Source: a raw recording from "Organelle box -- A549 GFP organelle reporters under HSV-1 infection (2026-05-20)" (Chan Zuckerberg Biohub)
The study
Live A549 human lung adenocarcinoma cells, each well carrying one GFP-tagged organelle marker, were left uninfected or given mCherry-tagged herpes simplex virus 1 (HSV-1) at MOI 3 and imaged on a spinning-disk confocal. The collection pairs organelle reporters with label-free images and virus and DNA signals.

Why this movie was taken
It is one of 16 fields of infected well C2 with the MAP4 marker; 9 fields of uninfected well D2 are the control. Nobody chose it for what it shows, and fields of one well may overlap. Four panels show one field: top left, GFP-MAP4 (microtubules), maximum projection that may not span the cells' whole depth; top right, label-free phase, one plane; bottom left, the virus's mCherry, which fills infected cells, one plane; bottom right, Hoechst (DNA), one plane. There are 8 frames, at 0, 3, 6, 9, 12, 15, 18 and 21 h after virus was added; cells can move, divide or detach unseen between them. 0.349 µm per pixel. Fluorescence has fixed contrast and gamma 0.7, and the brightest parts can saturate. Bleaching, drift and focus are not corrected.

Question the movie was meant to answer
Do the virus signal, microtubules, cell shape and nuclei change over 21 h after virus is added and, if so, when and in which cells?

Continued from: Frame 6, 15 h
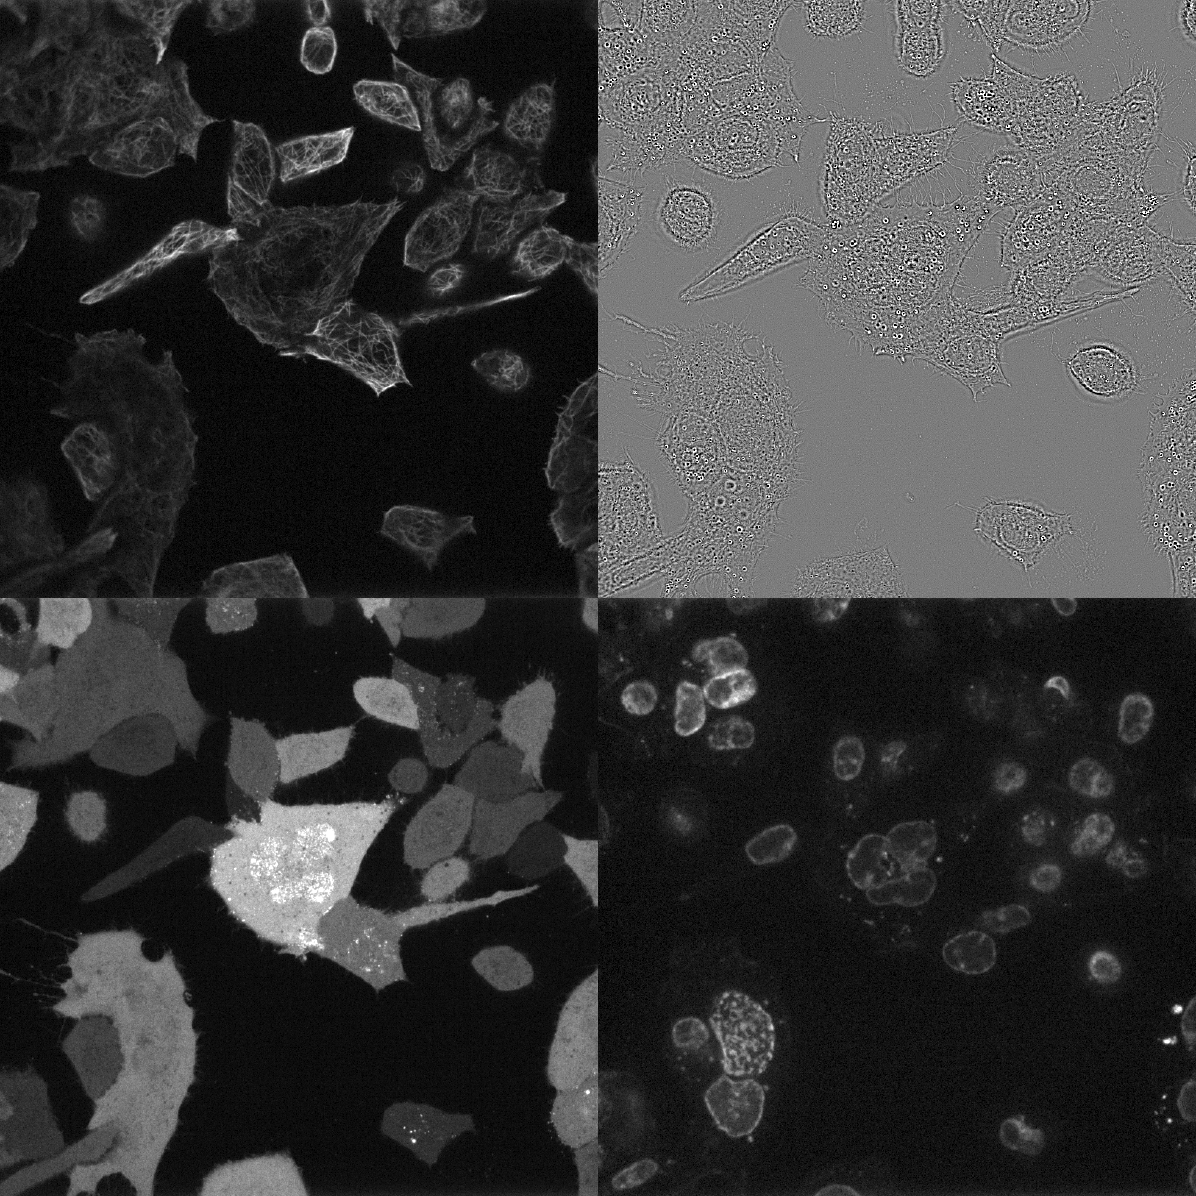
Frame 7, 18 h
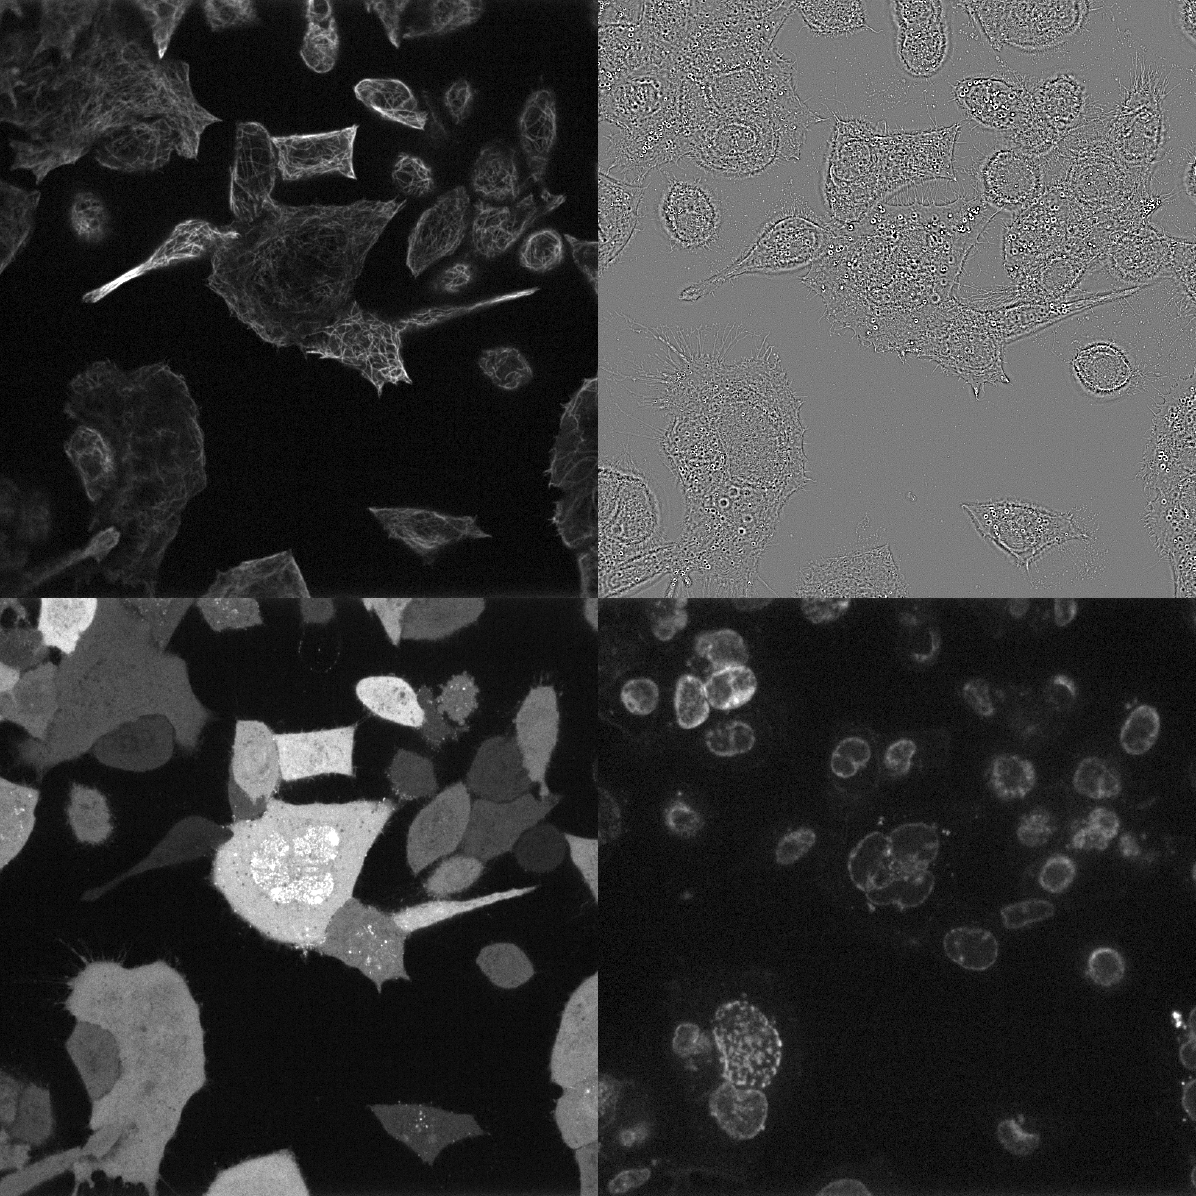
The virus's late stage deepens in the leading cell: the broad multinucleated cell's mCherry granules fill its nuclear lobes more sharply, matching thin Hoechst rims, while puncta at its lower margin thin out. Nuclear accumulation of tagged viral material is now likelier than perinuclear aggregates.

The microtubules outlast this. Curved MAP4 filaments run through the broad cell and are clearer again in the large flat cells, so even heavy viral expression leaves an array standing.

Slower infections advance, with mCherry climbing in the two cells above the broad cell. The dim spindle cell beside it draws into a teardrop with MAP4 bundled in its tail. A spread, speckled cell at the upper right collapses to a small dim strip beside a bright oval neighbour. The rounded cell that lay over it, probably the same one since a crescent of bright Hoechst stays in place, becomes ragged and more than doubles its mCherry.

One cell near the upper edge keeps a dark interior but gains mCherry dots around its outline, perhaps virions from neighbours bound to its surface, though membrane debris is possible. Its nucleus nevertheless shows a bright Hoechst crescent, which may be displaced chromatin, so infection without detectable reporter is possible.

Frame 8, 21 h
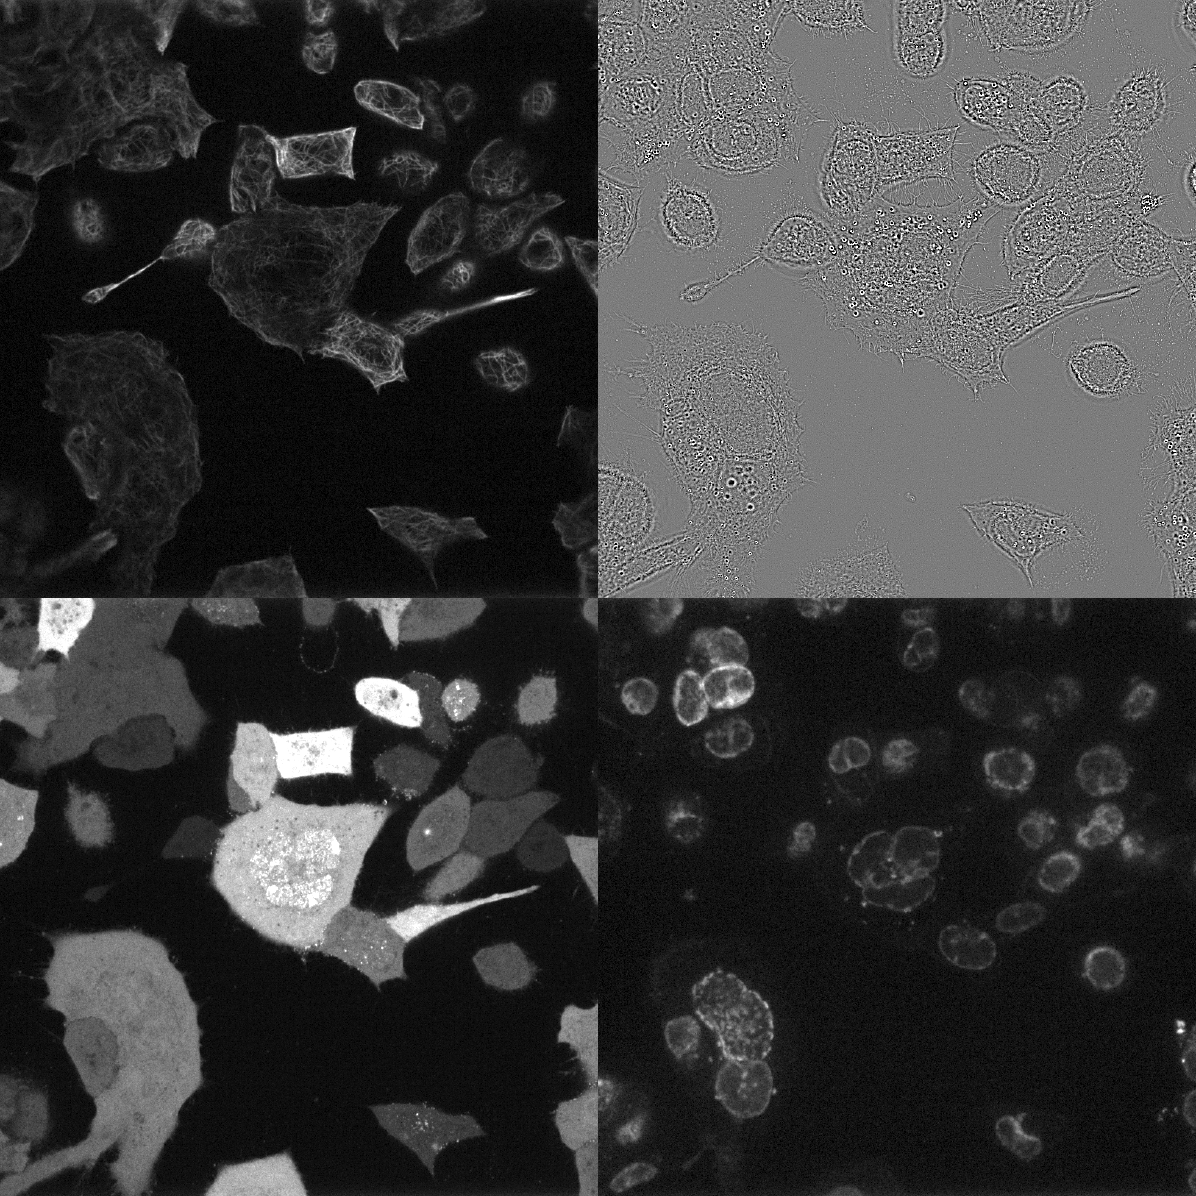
Late infection now proceeds at different speeds in neighbouring cells, and at 21 h most cells remain attached and their microtubules persist. The broad multinucleated cell has plateaued: its cytoplasmic mCherry barely changes and granules still fill its nuclear lobes. The angular and oval cells above it, and the bright oval farther up, continue to climb past it; the angular one nears saturation, and the farther oval encloses a dark, vacuole-like hole.

The teardrop cell retracts further, its body rounding while its tail thins to a MAP4-containing thread with a bulb still anchored at the tip. A cell at the right edge also pulls back, yet the large flat cells spread again, so retraction is not one-way. Their speckled nucleus lengthens and becomes notched, with chromatin beads along its rim. The ragged round cell at the upper right becomes compact and brighter, with the dim strip still beside it.

The dotted-outline cell's interior stays at background, yet its nucleus now shows Hoechst rims around hollow compartments like those of infected neighbours. It is probably infected without detectable reporter, so mCherry may understate infection; the dots may be bound particles or debris. Sharp mCherry borders still argue against widespread fusion.

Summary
HSV-1 delivers its genome to the nucleus, expresses genes there and, in known infections, builds replication compartments that push host chromatin outward (PMC6832731). MAP4 decorates the microtubules, which incoming capsids are known to ride. At 0 h the A549 cells form flat, joined patches without mCherry. By 3 h they begin to separate, with a trace of reporter in one broad multinucleated cell. By 6 h the sheet has broken up and that cell leads clear but uneven expression. Between 9 and 12 h mCherry spreads to most cells, while many nuclei develop Hoechst-rich rims and paler interiors, as expected if replication compartments grow. From 12 to 15 h mCherry granules gather at the leader's nuclei, and they still fill them at 21 h, when its cytoplasmic signal has plateaued and slower cells have overtaken it. Individual cells contract, respread or draw into teardrops, but most stay attached. Microtubule arrays thin or rearrange rather than disappear, unlike the dismantling reported in HSV-1-infected Vero cells (PMC2882321). At 12 h one group near the upper edge has probably fused, since unequal mCherry levels become even around three clustered nuclei, but sharp borders elsewhere argue against widespread fusion.

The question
Largely answered. All four features change. Shape starts to change by 3 h, and most of the break-up comes between 3 and 6 h, including in cells still without reporter; MAP4-positive cover falls from about 69% to 43% of the field by 21 h. Virus signal is clear from 6 h in the broad cell, the large flat cells and the cell that rounded at the sheet's edge, and reaches most cells by 12 h. Nuclear rims begin at 6 h in the broad cell and are common by 9–12 h. In two uninfected fields the cells instead stay joined, close their gaps and divide, and their nuclei keep even chromatin, so separation and rims probably reflect infection. MAP4 is less clear: its early sharpening and its dimming at 15 h do not follow mCherry level, and uninfected fields show similar swings, so focus and bleaching cannot be excluded. Which viral step causes the shape change is not shown.

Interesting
1. The leader's two lobed, fragmented-looking nuclei at 0 h become fuller, rimmed bodies by 12 h, still partly lobed, beside a third nucleus first seen inside it at 6 h. The isolated cell's ragged nucleus also smooths. Expanding replication compartments may inflate folded envelopes. The shape change is clear, the cause moderately likely. Imaging lamin and ICP8 in three dimensions, with and without a viral DNA polymerase inhibitor, would test it.

2. In the continuous mCherry area of the large flat cells, one nucleus has clumped chromatin from 12 h, coarse by 15 h, while its neighbour keeps mainly a rim. Nuclei sharing cytoplasm may progress independently, but these could be overlapping cells. Confidence is low; membrane labelling and photobleaching would test sharing, and ICP8 staining would compare replication.

3. The lower isolated cell contracts, then respreads by 15 h and stays spread at 21 h with dim mCherry and bright puncta. Its puncta may be captured virions or debris rather than its own product. The respreading is clear, the source of the puncta uncertain. Moving conditioned medium onto cells with blocked viral entry, then staining capsids, would help.

4. The dotted-outline cell has rimmed, hollow nuclear compartments at 21 h while its interior mCherry stays at background. It may replicate virus without detectable reporter. The contrast is clear, the cause uncertain; staining ICP4 and ICP8 in reporter-dark cells would test it.

